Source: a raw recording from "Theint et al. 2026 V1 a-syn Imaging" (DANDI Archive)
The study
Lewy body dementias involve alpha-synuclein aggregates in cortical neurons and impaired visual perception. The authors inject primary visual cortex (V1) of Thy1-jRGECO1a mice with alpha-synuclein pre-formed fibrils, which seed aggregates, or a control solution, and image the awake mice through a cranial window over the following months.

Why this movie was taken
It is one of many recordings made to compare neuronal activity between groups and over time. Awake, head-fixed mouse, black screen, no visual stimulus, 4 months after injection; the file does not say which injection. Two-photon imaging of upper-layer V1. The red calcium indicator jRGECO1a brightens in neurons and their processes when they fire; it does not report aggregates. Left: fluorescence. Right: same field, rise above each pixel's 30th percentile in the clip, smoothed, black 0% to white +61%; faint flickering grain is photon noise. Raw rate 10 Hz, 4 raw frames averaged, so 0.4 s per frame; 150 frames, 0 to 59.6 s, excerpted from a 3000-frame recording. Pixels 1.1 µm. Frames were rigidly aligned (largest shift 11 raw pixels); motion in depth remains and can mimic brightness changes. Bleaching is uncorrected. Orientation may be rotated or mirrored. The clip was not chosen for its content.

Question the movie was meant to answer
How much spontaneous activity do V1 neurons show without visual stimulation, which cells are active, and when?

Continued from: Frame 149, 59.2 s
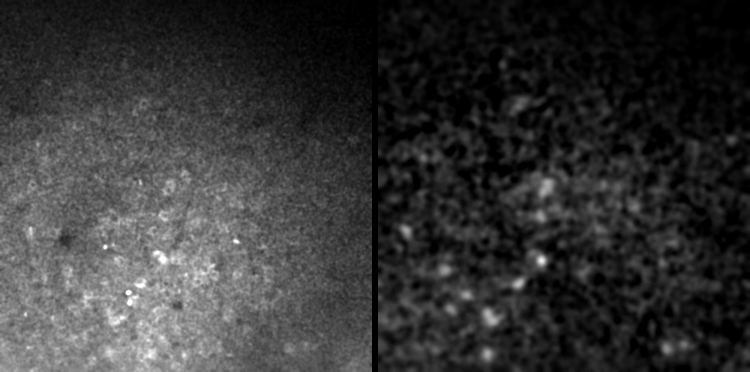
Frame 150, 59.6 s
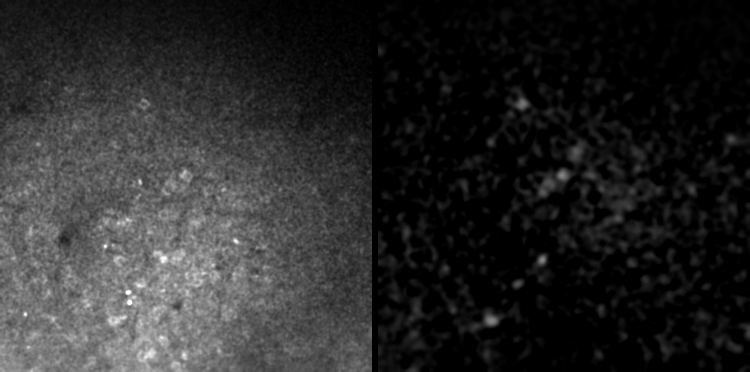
V1 loses the broad rise within one frame and returns to a few raised cells. The neuropil sinks to about 3% below its usual level, and several of the weaker bodies lose their peaks with it. Puncta are steady, and the cell rings stand out more clearly only because the glow around them has dimmed, so the late recruitment at 59.2 s was probably real and brief.

A compact central body and two bodies nearby are still raised, though dimmer, the central one at about half its 59.2 s signal. Unequal decline with a remnant is what calcium clearance with a little continued firing should look like. One of the two neurons that peaked together at 58.8 s is among them; the other is back near baseline. Elsewhere, one small ring strengthens and another newly stands out, and the clip ends before their decay can be followed.

Over the minute, V1 shows sparse, changing spontaneous activity, broken by brief co-activations and field-wide lulls. Tissue displacement confounds the clearest turnover at 42.0 to 43.6 s and 54.0 to 55.6 s, but most of the rest behaves as calcium signals should.

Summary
Upper-layer V1 neurons receive recurrent, feedback and thalamic input through the neuropil. Their spikes admit calcium, which jRGECO1a reports; in these mouse lines half the signal clears in 110 to 180 ms (PMC6181368), so a brief burst may fill one or two 0.4 s frames. With a black screen, internal drive probably dominates.

Over the minute, the network was mostly sparse, with a median of two or three bodies clearly raised per frame, and the raised cells kept changing. The neuropil rose broadly, by 7 to 17%, at 4.8, 11.6, 13.6, 22.4, 28.8, 36.4 to 37.2, 42.0, 52.4 and 54.0 s. Nine to eleven bodies joined at 4.8, 11.6 and 52.4 s, and most then faded at the indicator's pace. Field-wide lulls of about 10% came at 2.0 to 2.8, 10.8, 24.0 to 24.8, 39.6 to 40.8 and 56.4 to 57.2 s. From 37.2 to 39.2 s, about six neighbours rose and fell on separate schedules.

The tissue jolted at 42.0 to 43.6 s and again at 54.0 to 55.6 s. Between the jolts a partly different set of cells was visible and fired repeatedly, so the brain probably sat at a slightly different depth.

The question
This movie answers it partly. V1 neurons are spontaneously active without visual stimulation: usually a few cells at a time, in changing combinations, with brief co-activations when the neuropil rises. The best candidates are the graded decays after 4.8 and 52.4 s, the repeated cell at 15.2 to 16.4 s, the ring at 28.8 s, the staggered cells at 37.2 to 39.6 s, and the neurons of 44.4 to 53.6 s. The central body from 57.2 s is weaker: it was also raised for much of the first 37 s but missing between the jolts and from 18 to 22 s, so depth may gate it.

A reliable firing rate or active-cell count is not available, because 0.4 s frames merge spikes, neuropil leaks into somatic signals, and the jolts exchange cells. With one mouse of unknown injection, the movie says nothing about alpha-synuclein's effect.

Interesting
1. The neuropil swung together across 400 µm. Small puncta and cell outlines held steady through the lulls, and two recordings with almost no lateral shift swing as much, so blood absorption or depth motion is an unlikely main cause. Confidence is moderate that these are real changes in diffuse calcium. Stimulus-independent neuropil fluctuations in V1 are known to be coherent over at least 200 µm (PMC5519560). Rises were not reliably followed by lows. Arousal could drive the swings, although in darkness most V1 excitatory neurons respond little to locomotion (PMC5030095). Pupil and running records would test this.

2. Some neurons seemed to fire independently of the neuropil: cells stayed raised through the 47.6 s dip, and one rose alone at 57.2 s. Cell-specific drive or sparse local subnetworks could explain this. Confidence is moderate that cells and neuropil can part ways, low for the cause. Volumetric imaging with neuropil subtraction, then testing whether the same groups recur, would help.

3. Small puncta stayed bright without matching calcium-like rises, and dimmed strongly only at the jolts; beside one, a cell ring rose and decayed at 35.2 s. They are probably indicator in lysosomes, as reported for jRGECO1a in V1 (PMC4846379), or autofluorescent lipofuscin. Confidence is moderate. LAMP1 staining and emission spectra would test this, and comparing injection groups would show whether lysosomal load differs.

